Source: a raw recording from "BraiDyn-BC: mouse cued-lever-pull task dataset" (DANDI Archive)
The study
25 water-restricted, head-fixed mice were imaged over 15 sessions while learning to pull a lever with the right forelimb within 1 s of a tone and hold it for water. The collection was made to relate cortex-wide activity to movement and to behavioural change during learning.

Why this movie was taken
Training day 12 of 15 (92 of 146 trials rewarded), awake female VG1-GC#53, VGluT1-Cre::Ai162, 124 days old. Wide-field imaging through intact skull; GCaMP6s in excitatory neurons reports population calcium, not single cells. Olfactory bulbs top, visual cortex bottom, left hemisphere left. Left panel: blue-excited fluorescence, fixed contrast. Right: blue minus violet dF/F against each pixel's 25th percentile in this clip, -5.1% (black) to +27.8% (white); some vessel signal may remain. 199 frames, 0-59.4 s, 9 raw frames (30 Hz) averaged each, about 0.3 s; late-session excerpt. No spatial scale. Tones (0.2 s): 3.9, 10.2, 22.0, 43.3, 55.7 s; pulls after 3.9 and 55.7 s were too short. Water: 10.9, 22.6, 43.9 s. Other pulls include 14.9-17.4 (brief gap), 29.9-31.7, 37.8-38.3 and 50.3-51.0 s; the longest is 43.5-49.2 s.

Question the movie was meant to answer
Does cortical activity change around tones, pulls, licks, water and body movement, and if so where, when and how similarly between hemispheres and trials?

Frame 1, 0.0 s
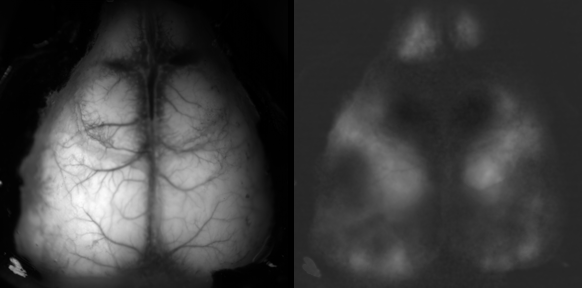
The dorsal cortex of an awake mouse is seen through intact skull, its two hemispheres divided by the midline sinus, with the olfactory bulbs in front and visual cortex behind. Excitatory neurons carry GCaMP6s, so each region's signal pools calcium from many cell bodies, dendrites and axons, and lags and smooths their spiking. In other work, sensory areas receive thalamic input and exchange signals with motor areas through long-range and callosal axons. Left motor cortex contributes most directly to control of the right forelimb, but movement and arousal usually engage both hemispheres. The task will test how tone, pull, licking and water recruit this network.

Nearly 4 s before the first tone, the cortex is already active in a patterned way. Roughly mirrored oblique bands, probably limb and trunk somatosensory cortex with more lateral face territory, stand above baseline, the right one more focal at its medial end. Posterior, probably visual, patches and both olfactory bulbs, the left more strongly, are also raised; sniffing could drive the bulbs. Paired frontal areas, probably motor, sit at or below their baseline. This fits ongoing posture, small movements or spontaneous activity, but one frame cannot separate these, and the slow indicator may retain earlier activity.

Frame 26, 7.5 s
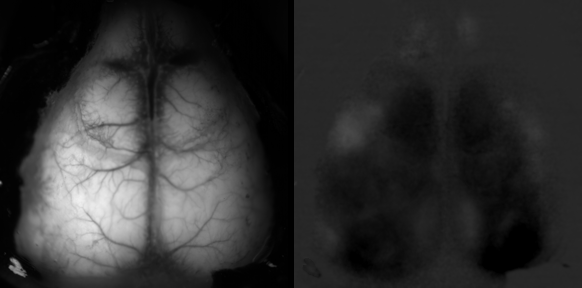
The first tone and the too-short, unrewarded pull after it coincide with a brief, cortex-wide recruitment of excitatory neurons in both hemispheres. Before that, visual cortex bursts on its own. The earlier somatosensory activity had mostly faded by 1.2 s, lingering in a right medial focus, probably hindlimb or trunk cortex; then, at 1.8 s, both visual areas jump from below baseline to about 13% on the left and 20% on the right within 0.3 s, with weaker medial frontal and retrosplenial activity and little limb response. The burst is over by 2.7 s. No tone or pull falls here and the load sensor records almost no body movement, so an eye movement, arousal or spontaneous drive is more likely than limb feedback. By 3.6 s limb and visual territories sit low while retrosplenial areas are modestly raised.

At 5.1 s frontal motor, limb and lateral face areas and the olfactory bulbs are all active, with a stronger left visual patch. By 6.3 s frontal activity has largely dropped, while somatosensory cortex and the bulbs remain high, perhaps through sensory feedback and sniffing. Lick contacts began with the pull and ended at 4.8 s, so tone, pull, licking and arousal cannot be separated; sinus and vessel signal contaminates part of the rise.

By 7.5 s most cortex is at or below baseline, except a left anterolateral patch, probably face or forelimb cortex. Water was therefore not needed for broad activation.

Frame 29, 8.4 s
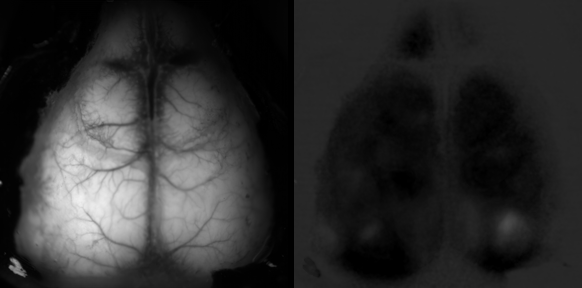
Activity shifts from anterolateral cortex to the visual areas while the rest of the excitatory network stays quiet. The left face or forelimb patch fades by 8.1 s, as expected when local spiking stops and GCaMP6s releases its calcium. The left olfactory bulb falls below its baseline, perhaps as sniffing subsides. Frontal and limb cortex remain low on both sides; against a 25th-percentile baseline this means relative quiet, not proof of active inhibition.

From that quiet state, a focus in right posterior, probably visual, cortex emerges at 8.1 s and strengthens by 8.4 s, with a weaker counterpart on the left. The cortex just behind each focus stays low, so only part of the visual territory is recruited. Paired positions suggest shared thalamic drive or callosal coupling, with unequal strength. No tone or listed pull falls here, so an eye movement, a visual change or spontaneous activity are all possible. Unlike the broad response near 5 s, this event is regional.

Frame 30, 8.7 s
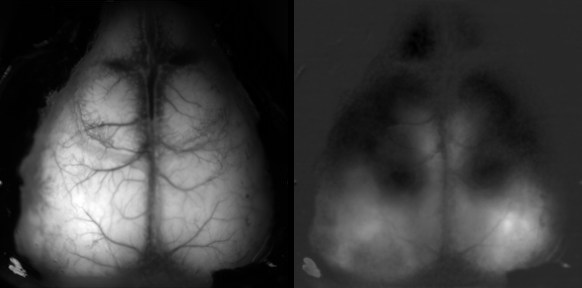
Within about 0.3 s, the focal visual event becomes a bilateral posterior and midline activation. Excitatory populations are now active across most posterior cortex in both hemispheres, including territory behind the original foci that was quiet at 8.4 s. The right focus remains the peak. Paired strips beside the midline rise too, probably retrosplenial cortex and, farther forward, medial motor or cingulate cortex.

In other work, visual, retrosplenial and medial frontal areas are reciprocally connected, so activity starting in visual cortex could have spread along these axons and across the callosum. Shared thalamic or arousal drive could also recruit them nearly together, and 0.3 s averaging hides the order.

Paired islands of probably limb or trunk somatosensory cortex, anterolateral cortex and the left olfactory bulb stay low, unlike the broad response near 5 s. With no tone or listed pull here, this argues against a strong limb movement and favours a visual, eye-movement or spontaneous event.

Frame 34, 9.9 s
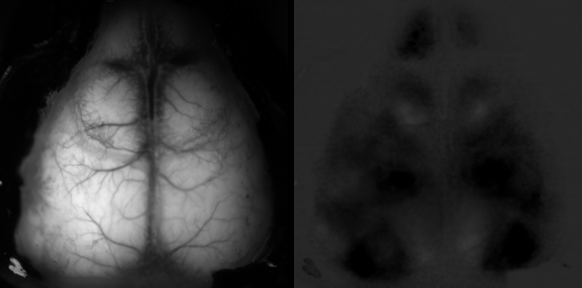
The posterior activation ends in under a second, leaving the excitatory network quiet just before the 10.2 s tone. It persists at 9.0 s with a weaker right peak, then drops across both hemispheres by 9.3 s. The paired posterolateral patches, probably primary visual cortex, fall furthest, the left first, and are well below baseline by 9.6 s, while the midline retrosplenial territory declines more gently. A shared loss of thalamic drive, perhaps with recruited local inhibition, could produce this steep bilateral fall. The undershoot shows low calcium, though imperfect blood correction could deepen it.

As posterior cortex quiets, a small mirrored pair of frontal foci, probably secondary motor cortex, appears at 9.6 s and weakens by 9.9 s. It could reflect visual–retrosplenial input reaching frontal cortex, a small movement or anticipation; the order alone cannot show transmission. Limb somatosensory islands and the left bulb stay low, so the coming tone meets a quiet sensorimotor cortex.

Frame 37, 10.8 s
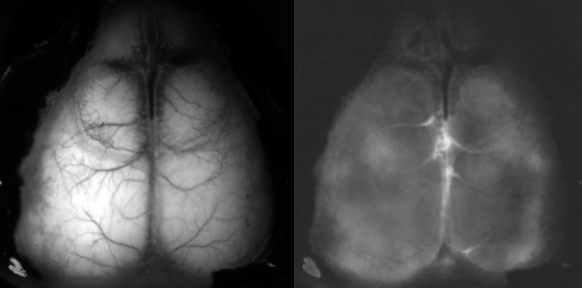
The tone and the rewarded pull recruit excitatory neurons across nearly the whole dorsal cortex, starting before water. Sensorimotor cortex is still quiet at 10.2 s, with only a slight posterior midline rise. By 10.5 s, retrosplenial, frontal and anterolateral areas rise in both hemispheres while posterolateral visual cortex lags; by 10.8 s visual cortex has joined.

Within this broad response, a left focus, probably forelimb sensorimotor cortex, stands a few percent above its mirrored site, as expected if it drives the right forelimb or receives its feedback. Right cortex instead shows frontal and lateral, perhaps face, activity. Because the rise is under way by 10.5 s, water at 10.9 s cannot have started it. Lick contacts begin with the pull at 10.4 s, however, so licking as well as lever movement could feed this first rise, and arousal could explain its breadth.

The sinus and its veins brighten most, probably from effort-related brain motion or blood change, so part of the diffuse rise may not be calcium. The bulbs only return near baseline, unlike at 5.1 s.

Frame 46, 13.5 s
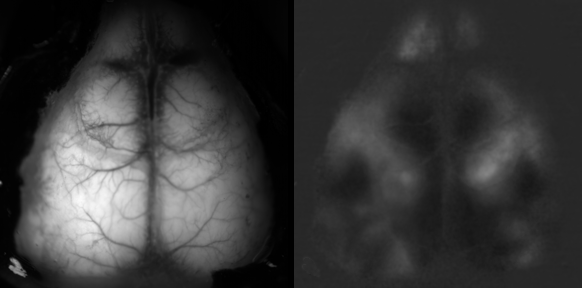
After water, the cortex-wide response sharpens into regions, then contracts to bilateral somatosensory cortex. By 11.4 s, limb or trunk populations are active on both sides, so the left-sided forelimb bias at 10.8 s was brief; right frontal cortex is active and paired posterolateral, probably visual, territories reach the strongest level of the trial, about 16-19%. Visual and frontal activity then fades over about 2 s, and by 13.2 s medial frontal and retrosplenial cortex lie below baseline. Oblique limb-to-face bands persist, sharper on the right.

Licking and holding the lever probably sustain the bands at first, but the last lick contact is at 12.0 s and the lever is released at 12.8 s, so neither drives them directly at 13.5 s. They are already fading, to about half their peak, which fits GCaMP6s decay plus continuing paw and postural feedback; the load sensor still records moderate movement. The olfactory bulbs, especially the left, rise from 11.7 s and only begin to fall at the end, perhaps with sniffing around drinking. Frontal loss before somatosensory loss also followed the unrewarded pull near 6.3 s, so this sequence does not require reward. The sinus signal fades alongside the broad rise, consistent with a transient motion or blood contribution.

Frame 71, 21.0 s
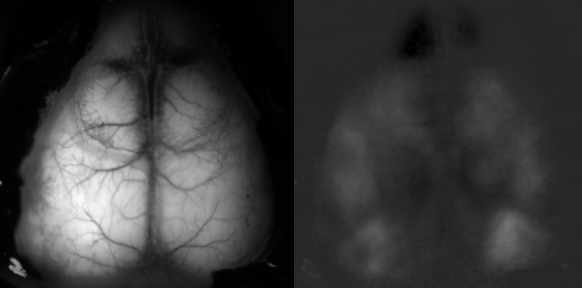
An uncued, unrewarded pull recruits much of the same network as the rewarded trials, so tone and water are not needed for it. Left anterolateral cortex, probably face or forelimb, leads: it strengthens steadily to about 9% by 14.4 s while the limb bands shrink to a right medial focus. Both visual areas then burst at 14.7 s, more widely on the right, just before the listed pull, while anterolateral cortex is still raised. The lever pull and lick contacts start together at 14.9 s, so orofacial or paw preparation could explain the lateral lead.

By 15.9 s right visual activity has collapsed and limb-to-face somatosensory cortex, lateral frontal cortex and the bulbs have risen. At 17.4 s, as the pull ends, somatosensory activity is broader and stronger, probably from paw, posture and whisker feedback, without a clear left forelimb bias, and left visual cortex rises again alongside it while the right stays low.

Within about 1.2 s most of this drops as body movement stops, and left posterolateral visual cortex falls well below baseline. By 21.0 s limb cortex is quiet, both bulbs are well below baseline, perhaps with reduced sniffing, and visual, frontal and lateral areas are modestly active. Visual and somatosensory activity therefore often take turns, but the two visual areas can part company, so direct suppression is unproven.

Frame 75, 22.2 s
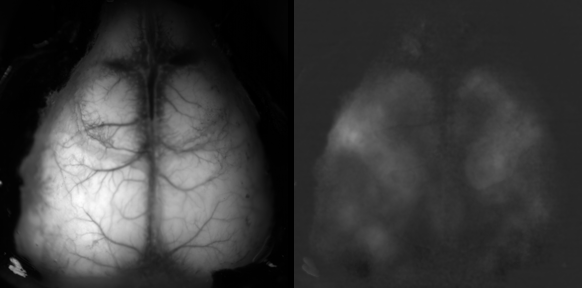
A visual-to-somatosensory switch is already under way when the third tone arrives at 22.0 s, so the tone cannot have started all of it. The right visual focus peaks at 21.3 s as frontal cortex quiets, then collapses by 21.9 s, with the cortex behind it falling below baseline. The left visual territory weakens too, though a small patch persists.

A left anterolateral focus, probably forelimb or face cortex, emerges by 21.3 s and strengthens through 21.9 s, well ahead of any equal right partner. Right-paw adjustment on the lever, whisking or anticipation could drive it. Limb cortex on both sides starts rising around 21.9 s, and by 22.2 s limb and frontal activity is clearer, still before water. Averaging blurs whether tone or early movement triggers this later part. The bulbs recover from their trough over the same 0.6 s, perhaps with renewed sniffing. Unlike the 10.2 s tone, this one meets an already engaged sensorimotor cortex.

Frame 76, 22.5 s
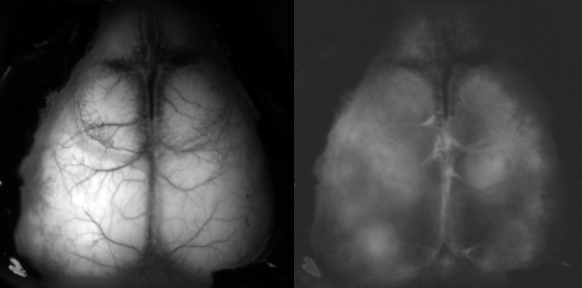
The network moves from a left anterolateral lead to broad sensorimotor recruitment within about 0.3 s of the previous frame, as the cued pull reaches its reward. Limb somatosensory, frontal and lateral excitatory populations rise together in both hemispheres, while the left forelimb or face focus loses its prominence. Limb activity is compact on the right and spreads as a more oblique band on the left, so right-paw use does not produce a simple left-sided response. Motor commands, paw and posture feedback, and arousal could all contribute; water at 22.6 s may fall within this averaged frame but cannot explain the rise at 22.2 s.

The left visual patch strengthens while its right counterpart stays weak, and cortex flanking the posterior midline is comparatively low, unlike the early retrosplenial rise at 10.5 s. Both bulbs rise, the left more, perhaps with sniffing. The sinus and its veins brighten abruptly as at 10.8 s, so effort-related motion or blood change probably inflates some of the diffuse rise.

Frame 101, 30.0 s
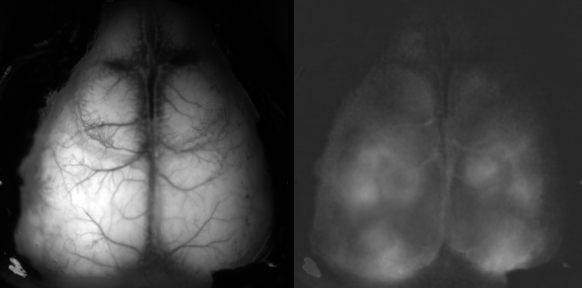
The second reward is followed by much the same sequence as the first: excitatory activity concentrates in limb-to-face somatosensory cortex, then contracts. The bands peak around 23.7 s, stronger on the right, while medial frontal cortex drops by 24.9 s. Licking and paw feedback probably drive them together, but they decline from about 24.6 s, soon after the last lick contact at 23.8 s and while the lever is still held until 26.0 s, so holding alone does not keep them up. Paired medial foci, probably hindlimb or trunk, remain at 26.4 s and nearly fade by 27.6 s, and the left bulb falls over the same seconds.

The left side does not simply fade: an anterolateral patch, probably face cortex, strengthens to 7-8% by 27.3 s with no lick contact and little body movement, so a small jaw or whisker movement, or internal drive, is possible. Left visual cortex stays active throughout while the right is quiet until about 27.6 s, so visual–somatosensory alternation is not obligatory and can differ between hemispheres. Visual cortex then rises strongly, the right to about 18% at 29.1 s, and paired lateral foci, probably whisker barrel cortex, emerge while the body is nearly still. At 30.0 s limb and, weakly, frontal populations join as the uncued pull and licking begin. Preparation, whisking or arousal could explain the visual and barrel lead.

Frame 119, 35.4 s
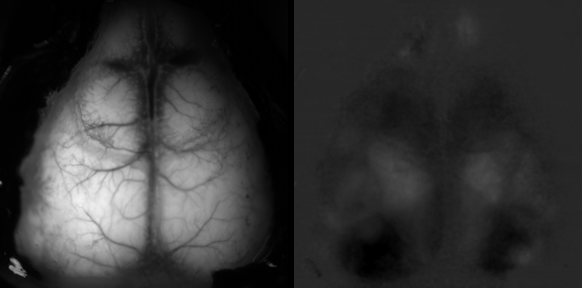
The uncued, unrewarded pull opens a long bout of excitatory activity that follows continuing movement, then stops almost everywhere within about a second. Limb, lateral and frontal populations rise by 30.3–30.9 s, frontal more on the right, as right visual cortex dims while the left stays active. The main pull ends at 31.7 s, but brief lever contacts follow at 32.0 and 34.3 s, and the load sensor records its strongest movement so far between 32 and 34 s. Frontal activity wanes by 32.7 s, both visual areas rise again near 32.1–32.4 s, and the medial limb foci climb to 16-20% by 33.6–33.9 s, above their level during the pull itself. Paw, hindlimb and postural feedback from this movement, rather than the pull, probably drives that second limb peak. The left lateral, probably barrel, focus becomes a quieter island, suggesting less whisker drive. The bulbs stay high from 31.8 to 34.5 s, perhaps with sniffing.

By 35.4 s limb cortex retains only a trace, frontal cortex and the left bulb are at or below baseline, and both visual areas are lowest, the left having dropped first. Loss of movement feedback and of arousal or thalamic drive could explain this, though residual blood signal may deepen it. The limb signal halves in under a second, so slow GCaMP6s decay accounts for only about a second of such tails.

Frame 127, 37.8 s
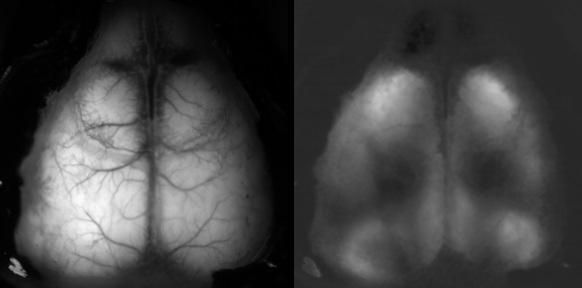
The excitatory network falls fully quiet, then frontal cortex fires its strongest activity of the clip just ahead of an uncued pull. By 36.3 s the last limb activity is gone and nearly all cortex lies at or below baseline, visual areas lowest. At 36.6 s a mirrored frontal pair, probably secondary and anterolateral motor cortex, rises to about 3% while visual cortex is still deeply low. This first rise goes no further; at 37.2 s the lateral visual areas, retrosplenial and midline cortex recover. At 37.5 s the anterolateral frontal pair jumps to about 14% on both sides together with stronger visual activity, and at 37.8 s, as the pull starts, it reaches about 19%.

The surge begins before the lever moves, with no lick contact and little body movement recorded, which fits preparation of the pull. In other mice making self-initiated lever pulls, widefield cortical activity predicts the pull seconds ahead [PMC9671502]. A small orofacial movement or rising arousal could still drive it, and its symmetry does not single out the right forelimb. Visual cortex is therefore not always first, although it does rise before the main frontal surge.

At 37.8 s visual activity eases slightly while limb islands remain quiet but begin to lift, consistent with somatosensory feedback arriving later. The bulbs stay low, arguing against strong sniffing, and the sinus stays darker than the cortex beside it, so this rise is probably mostly neuronal calcium.

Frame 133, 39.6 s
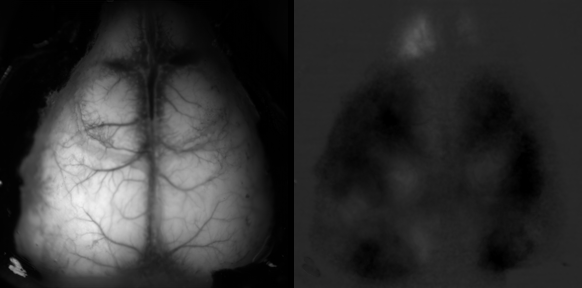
The brief uncued pull hands activity from frontal to somatosensory cortex, and the whole response ends within about 1.3 s of release. By 38.1 s frontal populations are already falling while the quiet limb islands fill in on both sides; by 38.4 s oblique limb-to-face bands stand out, clearest on the left. Frontal preparation followed by paw and posture feedback fits this order. The sensor records no lick contact with this pull, so tongue contact is not needed for the limb-to-face response, though other facial or postural movement could contribute. The left emphasis suits right-paw use, but the right band is active too, and both are weaker than after pulls accompanied by licking.

Visual cortex brightens again at 38.1 s, the right staying high to 38.7 s. It fades by 39.3 s and is well below baseline at 39.6 s, along with frontal and lateral, probably barrel, cortex; only faint medial limb foci remain. The bulbs trail the cortex, rising from 38.4 s to a peak near 39.0 s and already falling at 39.6 s, the left most, probably with sniffing. They also peaked after limb cortex in most earlier bouts, so this is a delayed bulb response more than an opposite one. The tail is shorter than after the 29.9 s pull, which was followed by further lever contacts and stronger body movement.

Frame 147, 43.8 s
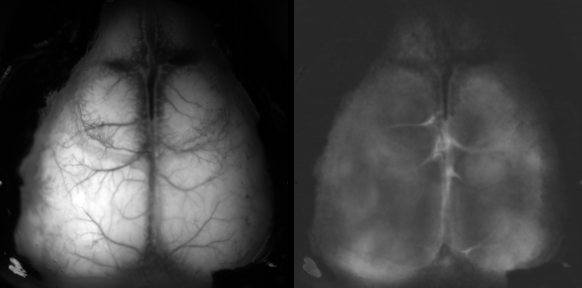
The third rewarded pull recruits excitatory neurons across both hemispheres from a quiet sensorimotor state. Just before the 43.3 s tone, at 43.2 s, medial frontal and limb cortex are below baseline, more so on the right, while visual cortex is near or slightly above it. By 43.8 s both visual areas, frontal, limb and lateral, probably face, cortex stand out, without a left forelimb bias. Tone, pull, arousal and licking, whose contacts begin with the pull at 43.5 s, are confounded, and water at 43.9 s may fall within this average. The sinus and veins brighten again, so motion or blood change probably inflates the diffuse rise.

Earlier, a brief event at 40.2 s recruits mainly right lateral visual cortex, with a left partner by 40.5 s. At 42.3 s a mirrored medial frontal pair, midline strips and visual territories activate while limb islands stay low, then fade by 43.2 s; little body movement is recorded. This burst resembles the posterior and midline event near 8.7 s more than the pre-pull surge at 37.5 s: its frontal peaks lie more medially and posteriorly and reach only about 7%, against 14%. It precedes the pull by about a second but has faded before the tone, so spontaneous or arousal-related drive is the simpler reading. The bulbs fall by 41.1 s and recover around the tone, probably tracking sniffing.

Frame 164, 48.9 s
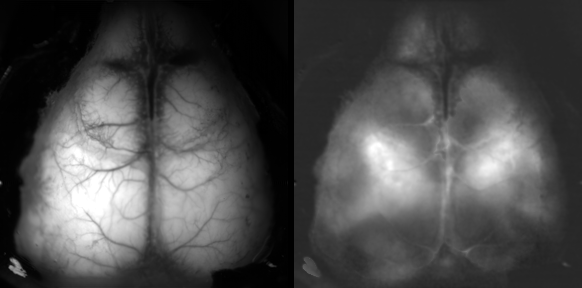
The long, rewarded pull contains two separate waves of limb somatosensory activity, so a sustained hold is not a steady cortical state. In the first, by 44.7 s, limb, lateral and frontal populations rise with left visual cortex. They then wane by 46.2 s, after the last lick of the drinking bout at 45.1 s and with the lever still held, leaving weaker limb foci while right visual cortex falls just below baseline.

Limb foci begin recovering by 47.1 s and surge at 47.7–48.0 s into strong bilateral bands, first and most strongly at the left anterolateral end, probably forelimb cortex, which climbs from about 7% to 26% by 48.9 s. The lever is still pulled and water came about 4 s earlier, so neither pull onset nor reward delivery directly triggers this surge; a single lick contact at 47.1 s precedes it. Body movement follows the same two-wave course: the load sensor falls to about the session average at 46–48 s and then more than doubles at 48–50 s. A postural shift or whole-body movement is therefore the likeliest source, with right-paw adjustment adding the left lead. Frontal cortex rises modestly, while visual areas stay comparatively low. The left bulb dips at 48.0 s, then recovers, perhaps with sniffing. Sinus brightening suggests motion or blood change, but the focal bands far exceed it.

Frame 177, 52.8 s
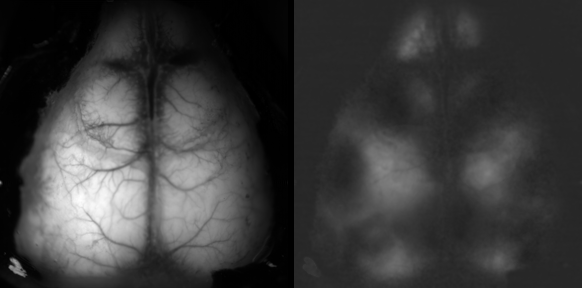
Limb somatosensory activity peaks around lever release, then becomes more medial as body movement reaches its highest level. At 49.5 s, just after the long hold ends, right limb-to-face cortex overtakes the left, which had led since 47.7 s, and a mirrored medial frontal pair joins. The right forelimb's release alone would not favour the right hemisphere, so left-paw movement or a postural shift probably contributes; no lick contact is recorded.

The uncued pull from 50.3 s produces no obvious separate wave: forelimb and frontal populations are weaker at 51.0 s than at 50.1 s, unlike the clear response to the brief pull at 37.8 s. Yet the left posteromedial focus, probably hindlimb or trunk cortex, does not decline with them. It holds at about 21-25% until 51.9 s, with a small second rise at 51.6 s, while the left anterolateral forelimb site falls. The load sensor records its largest movement of the clip at 50–52 s, so hindlimb and trunk feedback probably maintains this focus and may mask a small pull response.

Frontal activity wanes next, and limb foci drop sharply by 52.8 s as movement subsides, while compact paired visual patches persist. The bulbs stay high, the left most, probably with continued sniffing.

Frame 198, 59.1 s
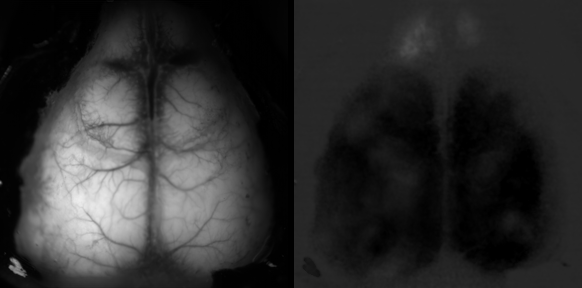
The last tone and its too-short, unrewarded pull recruit both hemispheres, then the cortex shuts down. Beforehand, limb activity is gone by 54.0 s, and at 54.3–54.6 s a burst involves visual cortex, mainly right, paired lateral, probably barrel, foci and paired medial frontal cortex, with almost no body movement. It ends by 55.2 s, and at 55.5 s nearly all cortex is at or below baseline. Retrosplenial and medial frontal activity then rises at 55.8 s, just after the tone, as the midline did near 10.5 s. This rise is new, but the pull and licking both start at 55.9 s, inside the same average, so the tone cannot be separated from movement.

By 57.0 s limb, lateral, frontal and left visual populations are strongly active, though sinus brightening suggests motion or blood change inflates the rise. By 58.2 s frontal activity has dropped, leaving bilateral limb-to-face bands and posterior visual patches.

At 59.1 s nearly all cortex is far below baseline. Both failed trials reach this quiet about 3.5 s after the tone, somewhat sooner than after the first two rewards. Those rewarded trials had longer licking (1.6 s against 0.8 and 0.3 s) and longer lever holds, so either could have prolonged the feedback. Delayed blood-volume change may deepen the fall. The bulbs are still raised but falling, trailing the cortex, probably with sniffing.

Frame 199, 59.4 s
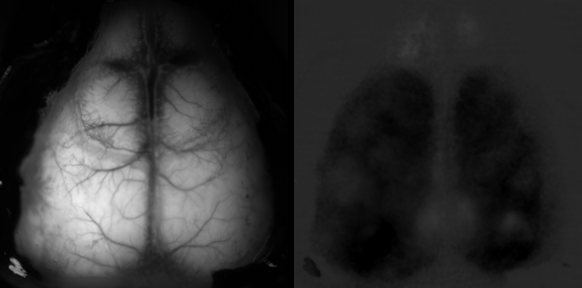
The quiet after the failed trial is already breaking up by region: paired posterior midline populations, probably retrosplenial cortex, recover from well below baseline to slightly above it within about 0.3 s, nearly equally on both sides. The compact right visual focus persists and a left lateral patch, probably barrel cortex, recovers partly, while left posterolateral visual cortex falls further and the last faint limb band on the left fades.

Retrosplenial cortex was also selectively raised in the quiet state at 3.6 s. With no tone or listed pull here, internally generated or arousal-related drive is plausible, shared through thalamic or callosal connections, though an unlisted small movement could also do it. Opposite changes in neighbouring areas argue against uniform blood-volume recovery, but residual signal from midline vessels could contribute. Both bulbs weaken, the left most, perhaps as sniffing eases. The clip ends here, so whether this rise spreads, as at 8.7 s, is unknown.

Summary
Excitatory neurons in sensory, motor and midline cortex form a long-range network that moves between quiet, regional activity and broad engagement. GCaMP6s reports its pooled, slowed calcium. Limb-to-face bands were active at 0.0 s, before any listed event. Visual bursts at 1.8 and 8.7 s came in near-stillness without tone or pull; the second spread to posterior and midline cortex. The failed pull after the 3.9 s tone recruited both hemispheres by 5.1 s; quiet followed by 7.5 s. Rewarded pulls broadly engaged cortex at 10.8, 22.5 and 43.8 s, and activity then contracted to somatosensory bands. Uncued pulls near 15, 30 and 38 s recruited similar regions; the last was preceded by the clip's strongest frontal activity, from 37.5 s. The 50.3 s pull added no separate wave. The long hold contained two limb waves, near 44.7 and 48.0 s, the second developing into the strongest limb activity of the clip. After the last failed pull, cortex fell far below baseline at 59.1 s; retrosplenial populations recovered first, at 59.4 s.

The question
The movie answers this partly. Cortical activity clearly changes around pulls and body movement: frontal, limb and lateral areas rise together in both hemispheres (10.8, 22.5, 43.8 s), then somatosensory activity often outlasts frontal activity (13.2, 24.9, 58.2 s). Limb activity follows the load sensor closely (r = 0.89 across 2 s bins; visual cortex 0.53). Hemispheres are most alike in limb and anterolateral frontal cortex (r about 0.97) and least in primary visual cortex (0.73), as in other mice, where monocular visual cortex was less bilateral [PMC6510533]. Trials share a sequence but differ in starting state, visual involvement and asymmetry. A modest left focus appears at 10.8 s, but right limb cortex is more compact at 22.5 s, and 43.8 s shows no left forelimb bias. Responses begin before water at 10.5 and 22.2 s and occur without reward. Every tone here was followed by a pull with licking within about 0.2 s, so these cannot be separated at 0.3 s resolution. Earlier sessions of this mouse help: forelimb cortex rose 8-13% after seven pulled tones but changed by only -10 to +5% after nine tones with no pull within a second, though the mouse was often disengaged then. Licking is not essential, since the 38 s pull had no lick contact, but bands after water declined soon after licking stopped while the lever was still held (24.6, 45.3 s). Vessel brightening inflates the broad responses.

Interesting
First, limb cortex surged at 48.0 s during a continuing hold, about 4 s after water, as body movement rose from 1.1 to 2.5 and then 3.4 times the session average. Whole-body or postural movement is the likeliest drive, and I am confident of the association; the 2 s sensor bins cannot show which came first. Paw video, finer load traces and muscle recordings aligned to many holds would test it.

Second, visual cortex repeatedly activates in stillness (1.8, 8.7, 29.1 s), sometimes shortly before a pull (14.7, 29.1 s). It often alternates with limb cortex, but left visual cortex stayed active alongside limb cortex after 22.5 s, so there is no fixed switch. Eye movement, arousal or internal drive are candidates. Confidence in the events is high, in the cause low; pupil, eye and whisker tracking, then silencing visual cortex, could separate shared drive from interaction.

Third, cortex shut down within about a second at 35.4, 39.6 and 59.1 s, each time as movement ended, while the bulbs usually trailed: in six of seven bouts they peaked 0.3-1.2 s after limb cortex. Loss of movement feedback and arousal probably quiets cortex while sniffing continues briefly. The timing is clear, but the depth could be partly haemodynamic. Respiration and pupil recording, thalamic electrophysiology and a calcium-insensitive control would test this.

